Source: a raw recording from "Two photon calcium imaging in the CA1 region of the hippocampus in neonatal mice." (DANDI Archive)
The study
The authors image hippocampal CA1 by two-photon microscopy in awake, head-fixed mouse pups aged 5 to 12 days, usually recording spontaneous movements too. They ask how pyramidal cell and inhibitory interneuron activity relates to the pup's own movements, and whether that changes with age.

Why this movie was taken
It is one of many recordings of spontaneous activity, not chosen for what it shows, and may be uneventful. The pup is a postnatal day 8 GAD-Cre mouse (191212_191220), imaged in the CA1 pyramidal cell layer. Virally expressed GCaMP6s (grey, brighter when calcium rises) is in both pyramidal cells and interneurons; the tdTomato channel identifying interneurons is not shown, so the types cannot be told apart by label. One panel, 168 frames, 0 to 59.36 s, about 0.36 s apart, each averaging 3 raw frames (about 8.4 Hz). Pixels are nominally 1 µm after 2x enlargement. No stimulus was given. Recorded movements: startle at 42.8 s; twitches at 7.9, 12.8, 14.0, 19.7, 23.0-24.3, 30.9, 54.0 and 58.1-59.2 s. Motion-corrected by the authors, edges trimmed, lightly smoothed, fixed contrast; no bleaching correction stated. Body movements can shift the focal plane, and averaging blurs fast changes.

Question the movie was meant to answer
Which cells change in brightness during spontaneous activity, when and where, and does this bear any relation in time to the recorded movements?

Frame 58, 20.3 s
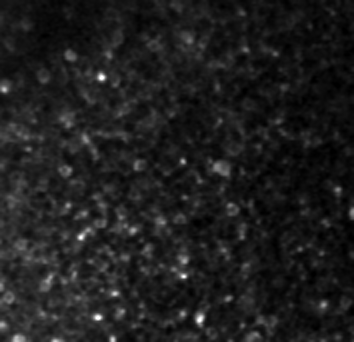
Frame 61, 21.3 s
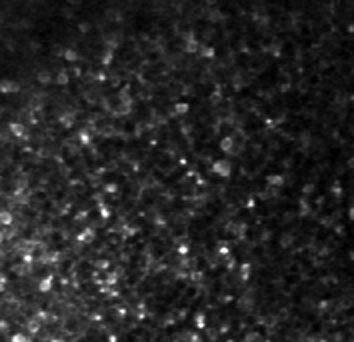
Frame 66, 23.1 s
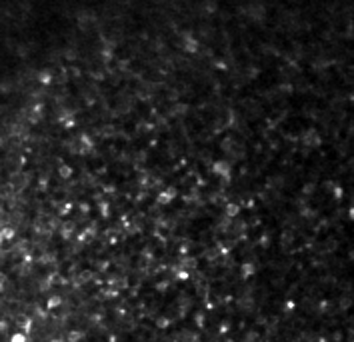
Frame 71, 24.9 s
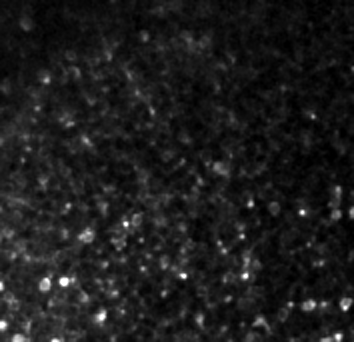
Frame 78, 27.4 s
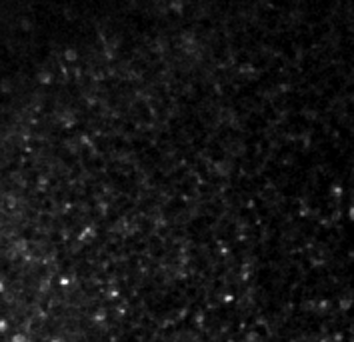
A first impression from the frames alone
One ring-shaped neuron appears early in two separate bursts and is gone by their peaks. The frames show a ring in the same place, faint at 18.5 s and clear at 20.3 s, then again at 30.2 s. Both times it comes before the main climb, and it is no longer distinct at 21.3-22.0 s or 30.9-32.0 s. Both bursts began before their recorded twitches (19.7 and 30.9 s). Other work on developing hippocampus describes early-firing hub neurons, often GABAergic, that can lead population bursts. A repeated leader is my inference. The main alternative is that tissue displacement near 18.1-18.8 s and from about 30.6 s brought the same cell into the plane twice.

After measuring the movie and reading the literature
Cell fires early in two of six bursts
In the hippocampus of an 8-day-old mouse pup, one ring-shaped cell was among the first to light up in 2 of 6 bursts of group activity but was late or not detected at the start of the others, a pattern that chance could give when hundreds of cells and several bursts are searched.

Whether this cell leads bursts cannot be settled here: the full session, the interneuron label and stimulation are unavailable. What can be checked is whether the cell fires early, and how often.

The sighting is real. A ring-shaped soma left of the large central cell is invisible in quiet frames, appears at 18.5 s and peaks at 19.2 s, then repeats at 29.5 and 29.9 s. The two images match at 0.935 and reach almost the same height. It fades before the field peaks near 22 and 32 s. Both onsets are over a second before the twitches at 19.7 and 30.9 s.

Movement is an unlikely cause. Lateral shift was at most 0.2 px; the dim surround kept its pattern, while the 12.8 s twitch visibly broke it; and the ring did not appear at that twitch. Axial position was not measured, image sharpness fell at both onsets, and the twitch pattern did not recognise the startle, so this is strong but not complete evidence.

The ring was truly near the front in both bursts: by first threshold crossing only 0-2 other regions were earlier, though up to 8 tied at 0.36 s resolution. Half-rise timing gave 17 and 2 earlier, and the field mean began rising one frame before it.

But that is 2 of 6 bursts. It was late at 36-45 s, undetected at 4-10 and 13-16 s, and ambiguous at 47-54 s. Order in one burst did not predict the other (Spearman -0.09, p=0.37). Over all burst pairs, repeats in the first 5% did not exceed chance significantly (p 0.20-0.25). The method detected two of three planted leaders.

Some numbers lean the other way. For just these two bursts the first-5% test gives p 0.02-0.24 by threshold; the ring's mean rank gives p=0.03; four regions were early in at least three episodes against 1.6 expected (p=0.08), and rank variance reached p=0.012 with one choice of episode limits. The cell and bursts were chosen by eye, so I read these as weak. None of three other movies had a significant excess of repeated early cells, with one borderline rank measure in the same pup.

The claim I keep covers one cell in one movie. Cause and cell type are untested. The source paper describes such bursts but, in the passages read, not their internal order. The nearest opened paper, PMC9762703, reports almost random recruitment into second-week CA1 bursts, which fits. Hub cells are known from slice stimulation; nothing here tests that.

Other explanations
1) Repeated leader, or a GABAergic hub cell driving bursts. For: 0-2 other ROIs ahead of it in each of two bursts, and a weaker event before the 44 s peak. Against: 2 of 6 bursts only; late or undetected in others; no significant excess over all burst pairs; drive and cell type untested. Probability about 0.05.

2) A tendency to join early without driving anything (excitability or early input). Supported only by the borderline measures listed above. Probability about 0.17.

3) Displacement bringing the cell into focus. Against: lateral shift at most 0.2 px; dim-pixel correlation 0.73-0.87 around onset against 0.74-0.82 in quiet frames, with a clear drop to 0.55 at the 12.8 s twitch; the surround change at ring onset does not resemble the change at that twitch (0.06, 0.03, -0.05; neighbouring twitch frames 0.47), and the ring does not appear there. Against my rejection: a sharpness index falls at both onsets, though neuropil glow would also do that; the startle change also does not resemble the twitch (-0.03), so that template does not catch every movement; axial position was not measured. Probability about 0.03.

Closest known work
Nearest, PMC9762703 (opened, passages): in vivo two-photon imaging of developing CA1 pyramidal cells in head-fixed mice; second-week bursts recruit cells 'in an almost random manner', and recurring patterns stabilise only after eye opening. Same: CA1 bursts with little fixed membership. Differs: it compares sets of co-active cells (P4, P11, P18), not first-to-fire order at P8. What is left as new: only one cell's early place in two bursts, which is not a result by itself.

PMC7486410 (opened, passages): stimulating single early-born GABA cells in P4-5 CA1 slices locked burst onset in 6 of 6, about 2.2 s later. Same: a cell ahead of a burst. Differs: identified and stimulated cells, in slices; its in vivo work was in adults.

PMC4949683 (abstract only): early-born GABA hub cells supporting CA3 synchrony.

PMC3704672 (abstract only): burst leaders in cortical cultures that consistently fire early, the consistency missing here.

PMC9363116 (source, opened, passages): burst and movement statistics; no order analysis found.

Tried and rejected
My first draft said 17 cells preceded the ring in burst 1. That came from half-rise timing; first-crossing timing puts only 0-2 ahead, so the wording was changed. A disc trace is lengthened by a bright dot in frames 59-60, so a shape template was also used; both give the same early ranks. The first ROI finder missed the ring and was replaced. Same-pup field matching failed in 8 orientations.

Raw-data handling: averaging 3 frames makes 0.36 s ties, so order within a frame is lost. The single plane hides cells that may lead from outside it, and fixed contrast with gamma 0.8 distorts amplitudes and clips bright cells. These cannot create a ring twice in one place, but they and the 60 s excerpt (504 of 12,500 frames) could create the look of a repeated leader.

